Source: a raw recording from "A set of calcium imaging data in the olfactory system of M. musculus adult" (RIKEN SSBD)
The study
In vivo two-photon GCaMP imaging of the adult mouse olfactory system (sensory neurons, their axon terminals, and mitral/tufted cells), comparing activity during nasal airflow and during odors at several dilutions.

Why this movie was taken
It is one trial of a concentration series in one mouse that includes valeraldehyde, benzaldehyde and blank (no odor) trials. The mouse is alive and tracheotomized, with artificial sniffing at one cycle per 0.6 s (inferred). GCaMP3 (brighter when calcium rises) is in mitral/tufted cells, probably their dendrites in glomeruli (inferred). Odor: valeraldehyde 1:8100 (inferred from the file label). Stimulus times are not recorded; onset at about 55 s is inferred from other trials, and the end is unknown. Both panels show the same 509 x 24 µm strip, 0.66 µm per pixel. Top: fluorescence in gray. Bottom: dF/F against the mean of 48-53 s, blurred (4 µm): black no change, red +30%, yellow +80%, white +150% or more, blue -25%, cyan -50%. There are 207 frames, 0.106 s apart, each the mean of 3 scans, covering 48.0-69.8 s of a 73 s recording. Motion and bleaching are not corrected, so drift can mimic signal.

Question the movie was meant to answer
Does fluorescence along the strip change around the inferred odor time or with the sniff cycle, and if so where, when and in which direction?

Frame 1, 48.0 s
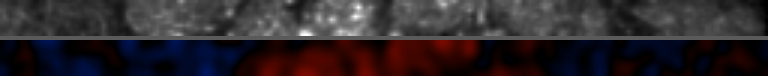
Mitral and tufted cells in the olfactory bulb of this living mouse are at rest with respect to odor but not silent: neighbouring groups already differ slightly in calcium about 7 s before the inferred valeraldehyde onset. The GCaMP3 signal falls into rounded, finely mottled territories roughly 50-80 µm wide with dimmer gaps between them, which fits dendritic tufts packed into glomeruli (median effective diameter about 78 µm in young adult mice, PMC12686850).

From other work, each glomerulus collects axons of sensory neurons sharing one odorant receptor, and these axons excite the tufts with glutamate. Local periglomerular and short-axon cells shape or suppress that drive. Many sensory neurons also respond to airflow itself, so sniffing without odor can pace mitral/tufted activity. Here a pump draws the air, so sniff timing does not depend on breathing. The trial asks which glomeruli a dilute aldehyde excites, inhibits or retimes against this rhythm.

In this frame the brightest central glomerulus and its neighbour toward the far flank sit about 7-8% above their own 48-53 s mean when averaged over each glomerulus, while the large glomerulus is about 4% below and the far flank is at baseline. Such percentages are probably underestimates, because the detector offset is not subtracted. The shared rise is probably airflow-driven calcium caught at one sniff phase, but a single frame cannot separate that from spontaneous activity or tissue movement; recurrence every 0.6 s would support it.

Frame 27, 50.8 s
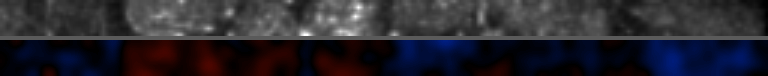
Before the inferred odor onset, the mitral/tufted tufts follow the airflow rhythm, with different glomeruli peaking at different phases of the sniff. The brightest central glomerulus and its neighbour toward the far flank rise together at 48.0 s and again at 49.8 s, three 0.6 s cycles later, while the large glomerulus on the other side dips. At 48.4, 49.0 and 50.8 s, all near another shared phase, that large glomerulus is up and the central neighbour down, as in the current frame.

These swings stay within about 12% of baseline and often stop at glomerular borders, with opposite signs side by side and the tufts staying in place. That argues against lateral drift and for receptor-specific input, perhaps timed by local inhibition. Not every glomerulus joins equally: one toward the far flank rises by about 8% at 48.4-48.5 s but only about 3% in some later sniffs. The glomerulus between the large one and the brightest central one wanders by up to about 10% with almost no sniff rhythm. Spontaneous fluctuation therefore also contributes.

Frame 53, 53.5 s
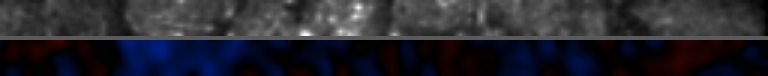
Before the inferred odor onset, the mitral/tufted tufts still look paced by airflow, and this stretch strengthens the case for glomerulus-specific timing. Folded on the inferred 0.6 s cycle, the large glomerulus is raised at 50.8, 52.6 and 53.1 s, all late in the same phase sequence. It is low at 51.7 and again at 53.5 s, three cycles apart. The brightest central glomerulus instead rises at 52.1 s, while the large one is near baseline, and falls at 53.1 s, while the large one is high. It peaks about 0.14 s later in the sniff.

The far-flank territory trails the large one by about 0.2 s, over a third of a cycle, so the two are often opposite: the far flank is about 7% low at 50.8 s and up 5-8% at 51.6-51.7 s. Differences in sensory-neuron airflow sensitivity or in periglomerular inhibition could set these lags. GCaMP3 is slow, so calcium peaks trail spiking. Amplitude varies from cycle to cycle, and no sustained rise has begun by 53.5 s.

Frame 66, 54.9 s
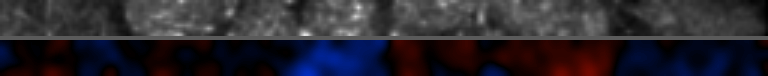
The mitral/tufted tufts remain in an airflow-paced state up to the inferred odor onset, and the sequence of glomeruli now repeats across neighbouring sniffs. The large glomerulus dips at 53.5, 54.1 and 54.7 s, exactly one cycle apart. In the first of these cycles it rises at 53.7 s while the brightest central glomerulus is still low. The central one follows at 53.9 s, rises again at 54.5 s, and is low by 54.9 s. This supports the lag of 0.1-0.2 s proposed earlier. The near-flank tissue runs opposite to the central glomerulus, down at 53.9 and up at 54.1 s.

Different airflow sensitivity of the sensory inputs, sharpened by local inhibition, could produce this order. The large glomerulus keeps the rhythm closely, but it stays near baseline at 54.9 s, where a rise of 5-9% is due.

The central dip of about 10% at 54.9 s matches its usual troughs, and a glomerulus toward the far flank rises by about 6%, close to its usual sniff peak. Neither is evidence of an odor response.

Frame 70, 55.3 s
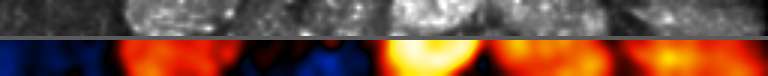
The mitral/tufted tufts now respond to what is very probably valeraldehyde, and they do so glomerulus by glomerulus within about 0.3 s, less than one sniff. Two neighbouring glomeruli between the brightest central one and the far flank jump by about 50% on average at 55.0 s. One climbs to about 110% by 55.2 s, with its core near 135%, while the other peaks near 80% at 55.1 s and is already falling. The far-flank territory rises clearly from 55.2 s, and the large glomerulus follows, reaching about 40% by 55.3 s.

These rises stop at glomerular borders and far exceed the airflow swings, with tufts staying in place, so drift cannot explain them; a blank trial of the same mouse has no comparable jump. The early pair probably receives more sensitive receptor input; weaker drive or feedforward periglomerular inhibition could delay the others. The early decline may reflect rapid inhibition or sniff phase. The brightest central glomerulus skips the airflow peak due near 55.1 s and the near flank falls about 7%, just beyond its earlier range. That hints at early suppression, but one sniff is too little to claim it. The faint 54.9 s rise may have been the response's start or an ordinary sniff peak.

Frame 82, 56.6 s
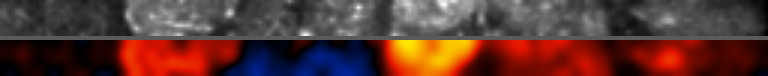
The mitral/tufted tufts now carry a sustained odor response that is re-driven by each sniff and shrinks over roughly two cycles. In the strongest responder, averaged calcium falls from about 110% to 70% at 55.5 s, recovers to about 100% at 55.7 s, drops to about 45% at 56.1 s, then rebounds to nearly 80% at 56.4 s. The far-flank territory follows the same phase, but its second rebound is small and it ends near 15%. The neighbour between them runs about 0.1-0.15 s ahead, peaking at 55.6 and 56.2 s and low at 55.9 and 56.6 s. Its rebound favours sniff phase over lasting inhibition as the cause of its early fall.

The large glomerulus peaks near 60% at 55.5 s, dips to 45% at 55.7 s, returns to 60% at 56.0 s and then falls, so it too follows the sniffs. Sensory-neuron adaptation and presynaptic GABA inhibition could weaken successive sniffs; from other work, bulbar circuits add to adaptation beyond the sensory input (PMC8474650). The two glomeruli between the large one and the strongest responder stay within about 10% of baseline. One of them exceeds 100% for benzaldehyde in other trials, so valeraldehyde recruitment is selective.

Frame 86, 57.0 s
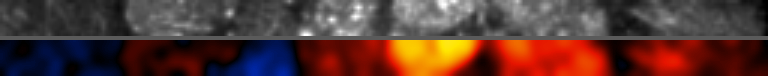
The mitral/tufted tufts go through about two-thirds of another sniff cycle, and the odor-responsive glomeruli are still driven in a staggered order. The large glomerulus recovers to about 35% at 56.7 s, then drops almost to baseline by 57.0 s, so its earlier fall was at least partly sniff phase. The strongest responder's early neighbour peaks near 45% at 56.8-56.9 s. The strongest responder itself falls to about 33% at 56.8 s and climbs back to about 60% by 57.0 s, one cycle after its 56.4 s rebound, with the far-flank territory rising alongside it.

The brightest central glomerulus turns from slightly below baseline to about 16% above it at 56.9 s, again about 0.2 s behind the large one. Their order matches that before odor, so valeraldehyde is probably adding to an existing airflow rhythm. The central rise itself need not be odor: in a blank trial of the same mouse this glomerulus reaches about 25% over the same seconds. The benzaldehyde-sensitive glomerulus between these two sits about 10% low, possibly through local inhibition. The strongest response is declining more slowly, as partial adaptation to continuing odor would produce, although lingering odor remains possible.

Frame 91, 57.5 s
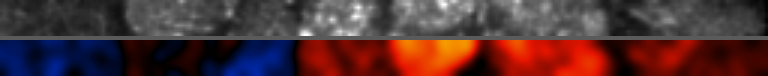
The odor-driven mitral/tufted tufts complete another sniff cycle in the same order of glomeruli, but with weaker drive. The large glomerulus rises first, peaking near 17% at 57.3 s, against about 35% one cycle earlier, and is back at baseline by 57.5 s. The strongest responder's neighbour peaks near 37% at 57.4 s, while the strongest responder is still leaving its trough of about 23%. That glomerulus then rebounds to about 41% at 57.5 s, and the far-flank territory begins to rise with it.

The large glomerulus is close to its pre-odor airflow range, whereas the strongest responder stays above baseline even at its trough. Slow GCaMP3 decay between sniffs, or continued input to sensitive receptors, could sustain it. The brightest central glomerulus dips at 57.2 s and recovers to about 16% at 57.5 s, again trailing the large one. The glomerulus between these two stays roughly 10-12% low throughout the cycle, so phase alone does not explain it. Its cycle mean stayed within about 5% before odor and is slightly raised at this time in a blank trial, which makes odor-linked lateral inhibition plausible; a small focus shift remains possible, but bleaching this quick does not.

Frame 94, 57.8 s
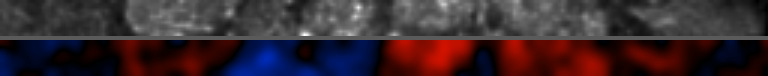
The mitral/tufted tufts enter the falling half of a sniff cycle, and the strongest responder drops to its lowest level since the odor arrived. Its calcium holds near 40% until 57.6 s, then falls to about 17% by 57.8 s, slightly below its previous trough. This decline probably combines GCaMP3 decay with little new sensory input between inhalations, and says little yet about the next sniff. The far-flank territory peaks near 14% at 57.6 s and fades towards baseline, keeping its phase with the strongest responder. Their neighbour falls earlier, from about 29% at 57.5 s to 11% by 57.7 s, as its earlier peak predicts.

The large glomerulus is slightly low at 57.6-57.7 s and rises to about 6% at 57.8 s, so it again leads the next cycle while the brightest central glomerulus drops about 6% below baseline. That opposition resembles the pre-odor pattern. The near flank recovers from its dip, suggesting phase, but the glomerulus between the large and central ones remains roughly 10% low; lateral inhibition and a small focus shift both remain possible.

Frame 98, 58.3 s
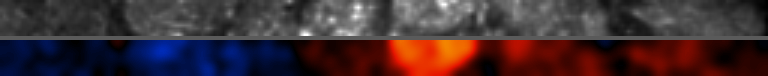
The mitral/tufted tufts are driven through another sniff cycle, and the strongest responder's peak has stopped shrinking for now. Its calcium bottoms near 12% at 57.9 s, then rebounds to about 42% at 58.2 s, matching the peak one cycle earlier, and stays close to that at 58.3 s. A deeper trough with an equal peak suggests that less calcium carries over between sniffs while each sniff still brings comparable sensory input. Probably some valeraldehyde, delivered or lingering, still reaches partly adapted receptors.

The order holds: the large glomerulus leads and is already fading by 57.9 s, the strongest responder's neighbour peaks near 27% at 57.9-58.1 s, and the strongest responder follows with a weak far-flank rise of about 10%. The large glomerulus now leads the central one by about 0.2 s, against roughly 0.14 s before odor, while the central one keeps its place in the sniff. Odor therefore seems to have moved the large glomerulus about 50 ms earlier, a retiming that a blank trial does not show. The central one flips from below baseline to about 12% above as the large one sinks about 9% below. That dip is only just beyond its pre-odor range, so it is not clear odor inhibition.

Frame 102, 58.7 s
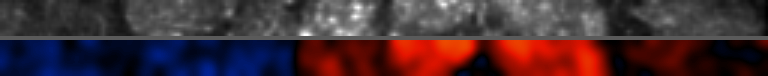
The mitral/tufted tufts receive another sniff's worth of drive, and the neighbour of the strongest responder is re-excited about as strongly as in the last cycle. The strongest responder falls from about 40% to 13% by 58.6 s, then turns up to about 26% at 58.7 s, still short of a peak. Its neighbour rises first, from about 7% at 58.4 s to 23-26% at 58.6-58.7 s, matching its previous peak of 27%. Odor still reaching partly adapted receptors probably explains this.

A compact patch at the neighbour's far-flank edge is the brightest part of the rise, near 17% at 58.5 s while the whole glomerulus averages 13%. It swings more strongly than the rest but leads by only about 0.03 s, less than a frame, so it could be a more strongly driven tuft subset or a separate small glomerulus rather than a site of clearly faster input.

The large glomerulus climbs only to baseline at 58.5 s and sinks again, continuing its decline from one cycle's peak to the next (about 35, 17, 6 and 0%). Adaptation plus lateral inhibition could do this, but slow focus drift may contribute. The brightest central glomerulus again rises just behind it.

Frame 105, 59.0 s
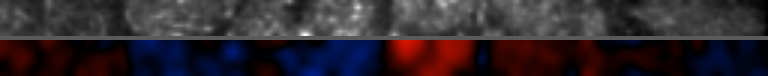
The mitral/tufted tufts pass into the falling half of this sniff cycle, and the two odor-responsive glomeruli switch off in the order they switched on. The strongest responder's neighbour drops first, from about 26% to 17% by 58.8 s and to roughly 6% by 59.0 s. Its compact patch falls with it, so the decline does not show that the patch is a separate glomerulus. The strongest responder peaks near 33% at 58.8 s, about a fifth below its last two peaks, then sinks to about 15%.

The neighbour loses more than half of its signal within 0.2 s, fast for GCaMP3, so its excitatory input probably stops abruptly, perhaps helped by periglomerular inhibition. Sniff-linked tissue movement could add to the drop, although the tufts move laterally by well under a micrometre.

The near flank rises slightly above baseline as the brightest central glomerulus falls about 7% below it, keeping their opposite phases. The benzaldehyde-sensitive glomerulus beside the central one returns almost to baseline, which argues against bleaching as the cause of its earlier low signal.

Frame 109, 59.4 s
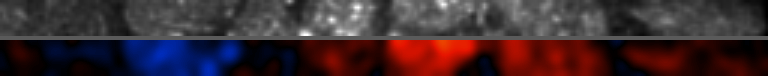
The mitral/tufted tufts are driven through another sniff, now with odor drive that has weakened somewhat. The strongest responder empties to about 7% at 59.1 s, its lowest since the odor arrived, then rebounds to only about 25% at 59.3-59.4 s. Its earlier peaks were about 42 and then 33%, so its drive is declining slowly. Further receptor adaptation or clearing of valeraldehyde would both fit.

The neighbour again leads, rising from about 6% at 59.0 s to about 25% at 59.2 s, close to its last two peaks, and falling by 59.4 s. Its compact patch is again the brightest part. The far-flank territory rises by about 8% alongside the strongest responder.

The brightest central glomerulus reaches about 18% at 59.3 s, its largest rise since onset and beyond the 12% it reached before odor. This is not specific to valeraldehyde: in a blank trial of the same mouse it swings to 22-27% between about 56.5 and 61.5 s, so a change in delivered air or a trace of odor probably drives it. What is odd here is that the rise builds so late, as if odor-linked suppression were easing. The large glomerulus only approaches baseline at 59.1 s before sinking about 11% below it, so its peaks do not recover.

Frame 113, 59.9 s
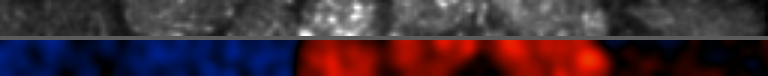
The mitral/tufted tufts complete another sniff cycle, and the strongest responder has now lost almost all of the calcium that used to carry over between sniffs. It falls from about 25% to 4% by 59.7 s, its lowest trough since onset, then turns up to about 17% at 59.9 s, where the rise is not yet complete. Each sniff therefore still brings input, and its size cannot be judged until the peak. Its neighbour again leads, already near 20% at 59.7 s and 22% at 59.9 s, with the compact patch slightly brighter, so this glomerulus is holding its drive better.

The brightest central glomerulus swings from just below baseline at 59.6 s to about 19% at 59.9 s, repeating its larger rise one cycle earlier. That makes a one-off variation less likely; a blank trial shows similar swings, so stimulus airflow rather than valeraldehyde is the likely driver, perhaps with inhibition easing. The large glomerulus climbs only to just below baseline at 59.6 s, then sinks with the near flank and the glomerulus beside the central one. Its suppressed peaks could reflect lateral inhibition, adaptation or slow drift.

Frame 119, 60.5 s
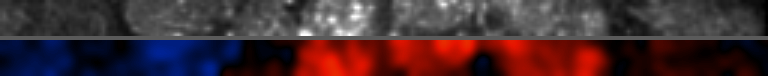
The mitral/tufted tufts complete another full sniff cycle, and the strongest responder is still being driven as hard as one cycle earlier. Its calcium peaks near 29% at 60.0 s, against 25% the cycle before, empties to about 8% by 60.3 s and is back near 20% at 60.5 s. Its neighbour again leads the next cycle, rising from about 5% at 60.2 s to 21% by 60.4 s, with the compact patch slightly brighter.

The brightest central glomerulus repeats its larger swing for a third cycle, from near baseline at 60.2 s to about 23% at 60.5 s. Its troughs have also risen, from about 7% below baseline at 59.0 s to slightly above it. By now it matches a blank trial, so suppression by the odor may have eased; slow movement could also add signal. The large glomerulus peaks just below baseline at 60.3 s and sinks again to about 9% low. These opposite slow trends argue against uniform bleaching, though not against local focus drift.

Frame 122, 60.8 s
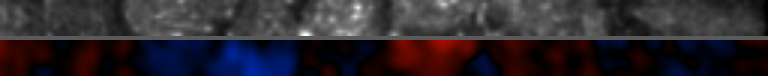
The mitral/tufted tufts enter the falling half of this sniff cycle, and the strongest responder still gets nearly the same drive as one cycle earlier. Its calcium peaks near 27% at 60.6 s, 0.6 s after its last peak, then sinks to about 10% by 60.8 s. Its neighbour and compact patch are already falling at 60.6 s, so the pair keeps its order. This nearly steady peak probably reflects odor still acting on partly adapted receptors. In the neighbour, part of the drive may be stimulus airflow, because it rises to about 12% in a blank trial; the strongest responder barely does.

The brightest central glomerulus drops from about 23% at 60.5 s to baseline, while the near flank swings from below to slightly above it. The central one returns almost to the floor of a cycle ago, so its larger swings look sniff-driven rather than a steady gain from focus drift.

The benzaldehyde-sensitive glomerulus falls from baseline at 60.5 s to about 9% below as the large glomerulus starts to recover. It has shown almost no sniff rhythm in this trial, so this is more likely a spontaneous or inhibitory fluctuation than a sniff phase, and it is too quick for bleaching.

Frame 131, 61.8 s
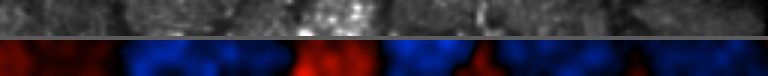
The mitral/tufted tufts of the odor-responsive pair lose their drive within about one sniff, probably because valeraldehyde delivery ends near 61 s. The neighbour makes one last weak rise, to about 8% at 60.9 s, compact patch included, but is about 5% below baseline at 61.5 s, where its next peak was due. The strongest responder falls below baseline at 61.1 s, misses its expected rebound, and stays about 10-12% low from 61.3 to 61.8 s.

The airflow has not stopped: the brightest central glomerulus peaks near 19% at 61.1 s, dips just below baseline at 61.4 s and is near 17% again at 61.7 s. This separates the pair's drive from sniffing alone and fits sustained odor on adapted receptors.

The undershoot exceeds the pair's pre-odor range and has no counterpart in a blank trial, so it follows the odor; it could reflect outlasting periglomerular inhibition or adapted receptors responding less to airflow. The far flank and large glomerulus are also low, while the near flank turns 6-10% above baseline and a thin bright structure beside the strongest responder brightens. A focus shift may therefore contribute, although opposite changes in neighbouring territories do not fit simple signal loss.

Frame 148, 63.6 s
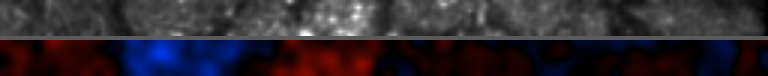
The mitral/tufted tufts stay in an airflow-paced state through about three more sniffs, and the undershoot that followed the odor response is lifting slowly. The brightest central glomerulus peaks at 61.7, 62.3, 62.9 and 63.5 s, but its peaks shrink from about 17 to about 10%, back to their pre-odor size. The same shrinkage follows about 61.5 s in a blank trial, so the stimulus airflow has probably ended as well as the odor. The near flank peaks at 62.0, 62.6 and 63.2 s, now 11-14% above baseline. Neither of the odor-responsive pair rebounds to its odor-driven level, which supports valeraldehyde delivery having ended.

The strongest responder is least depressed when the central glomerulus is high: about 12% low at 62.1 s, 4-6% at 62.4 and 62.9 s, and low again at 63.2 s. It reaches baseline at 63.6 s with its neighbour and the far flank. Airflow input therefore probably still reaches it through fading inhibition or receptor adaptation. The thin structure beside it fades as well, so reversing focus drift could contribute. The large glomerulus stays about 8-14% low throughout, and its sniff rhythm has shrunk to less than half its pre-odor size, as lasting inhibition or adapted airflow input would produce.

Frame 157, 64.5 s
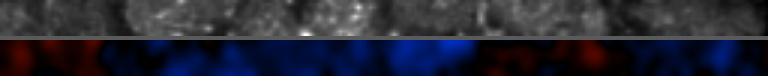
The mitral/tufted tufts remain in the airflow-paced state after the odor, and the large glomerulus still shows a sniff rhythm despite its low mean. Its calcium sits about 15% low at 63.7 s, partly recovers to 7% low at 63.9 s, sinks again by 64.3 s, then nears baseline over much of its area at 64.5 s, one cycle later. The brightest central glomerulus rises again at 64.1 s, about 0.2 s after the large one, so the pre-odor order survives valeraldehyde, though this peak is weak, near 6%.

The strongest responder falls from baseline at 63.6 s to about 7% low and reaches 10% low at 64.5 s. Much of that is a sniff-phase trough, because it regularly trails the large glomerulus by about 0.25 s and the large one is at its peak here. Its mean still lies a few percent below baseline, so some undershoot persists; inhibition, receptor adaptation or focus drift could explain it. Its neighbour's compact patch brightens by about 6% at 64.5 s, after a weaker rise one cycle earlier, as returning airflow drive would produce.

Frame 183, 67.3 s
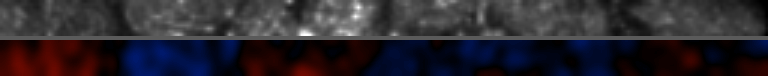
The mitral/tufted tufts stay paced by airflow after the odor, and the large glomerulus now recovers its peaks. Its calcium is about 10% low at 64.9 and 65.5 s and 7% low at 67.3 s, matching cycle phases, but its peaks climb from 2% below baseline at 65.1 s to 3-4% above it at 66.3 and 66.8 s. This growing swing with raised peaks argues against bleaching; fading adaptation or lateral inhibition is likelier, though focus could also be drifting back. The brightest central glomerulus peaks near 11% at 65.9 s, three cycles after 64.1 s, and again at 66.5 and 67.1 s, so the timing persists sniff by sniff. It is still slightly raised at 67.3 s as that last peak decays.

The strongest responder is near baseline at 65.5 and 65.9-66.0 s, but 7-8% low at 66.3 and 66.8 s, close to the phase of 64.5 s. This alternation supports a sniff-phase trough over continuous inhibition. The neighbour's compact patch brightens by 4-6% at 66.3-66.4 s, three cycles later, a swing like its pre-odor one, so regular airflow drive has returned to it.

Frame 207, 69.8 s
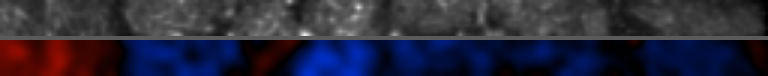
The mitral/tufted tufts end the trial still paced by airflow, with the opposing glomerular phases back and no renewed odor-sized response. The large glomerulus is low at 67.3, 68.5 and 69.8 s, about two sniff cycles apart, while the near flank is about 8-11% high each time. It rises about 6% at 68.1 and 69.4 s, so its peaks are fully back to their pre-odor size. The brightest central glomerulus reaches about 12% at 67.7 s, then falls about 10% below baseline at 68.5 s and 14% at 69.8 s, slightly deeper than any trough before odor.

The strongest responder is about 7-8% low at 68.1 and 69.4 s, as the large glomerulus peaks, but near baseline at 68.5-69.0 s. Its 7% dip at 69.8 s falls on the descending side of the same rhythm. This supports a sniff-phase trough over continuous inhibition. Low signal across most glomeruli in the last frame is therefore mostly phase: averaged over whole sniffs, their calcium lies within about 6% of baseline. The near flank stays slightly raised, which argues against uniform signal loss, though slight focus drift could contribute.

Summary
Mitral and tufted cells receive odor and airflow input from sensory neurons in glomeruli, where local interneurons can reshape it. From 48 to 54.9 s, their probable dendritic tufts swing within about 12% of baseline, locked to the 0.6 s sniff. Different glomeruli peak at different phases, and one shows almost no sniff rhythm.

At 55.0 s two neighbouring glomeruli jump. Averaged over each glomerulus, one reaches about 110% and the other about 80%, and the far flank and large glomerulus follow within about 0.3 s. The strongest responder is then re-driven every sniff, with peaks shrinking to about 40% by 57.5 s and levelling off at 25-30% from 59.4 s. Its neighbour peaks about 0.15 s earlier. The large glomerulus loses its response by about 57.5 s, and its later peaks fall to or below baseline.

Near 61 s the pair loses its rhythmic drive and dips below baseline, probably because odor delivery ends. The brightest central glomerulus keeps swinging, so airflow continues. The large glomerulus regains its peaks by about 66 s, and the trial ends in an airflow-like rhythm at 69.8 s.

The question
The movie answers this largely. The odor-time increase is clear: four territories rise between 55.0 and 55.3 s, far above the earlier swings and bounded by glomerular borders. A blank trial of the same mouse has no such jump. By 60.8 s only about 10% remains in the strongest responder, and after 61 s the response is gone.

Sniff-linked rises and falls before, during and after odor are well supported by recurrence at 0.6 s in nearly every glomerulus. Not every change is odor: in the blank the brightest central glomerulus also swings to 22-27% from about 56.5 to 61.5 s, with smaller rises in the strongest responder's neighbour and the far flank. Here the central rise is weaker at first and matches the blank only by about 60 s, as early suppression by odor would produce.

Lasting decreases of about 10% appear during odor in the glomerulus beside the central one, and after odor in the large glomerulus and strongest responder. They exceed the slow pre-odor and blank variation there, but true inhibition is not settled, because lost airflow drive or a small focus shift could contribute. Odor identity and timing are inferred, and each condition compared is a single trial.

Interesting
1. The large glomerulus leads the brightest central one by about 0.14 s before odor, 0.20 s during it and 0.15-0.16 s late in the trial. The large one moves about 50 ms earlier in the sniff while the central one stays put, and the blank shows no such shift. Odor may therefore retime a glomerulus even after its mean response has gone. I am moderately sure. Repeating the trial across concentrations with recorded pump phase would test this.

2. The strongest responder's troughs fall from about 45% at 56.1 s to 4-8% near 60 s, while its peaks level off at 25-30%. A sustained component may adapt faster than the sniff-driven one. I am fairly sure of the pattern but not its cause. Imaging sensory axon terminals and using longer odor pulses, with and without GABA-B block, could separate presynaptic from postsynaptic adaptation.

3. After about 61 s the strongest responder undershoots by about 10%, and the large glomerulus stays about 10% low with a shrunken sniff rhythm until about 65 s, while the near flank turns about 8% high. The blank shows none of this. Outlasting inhibition or adapted airflow input could explain it. I am unsure, because focus may have shifted. Co-imaging a calcium-insensitive marker and repeating the trial would test it.

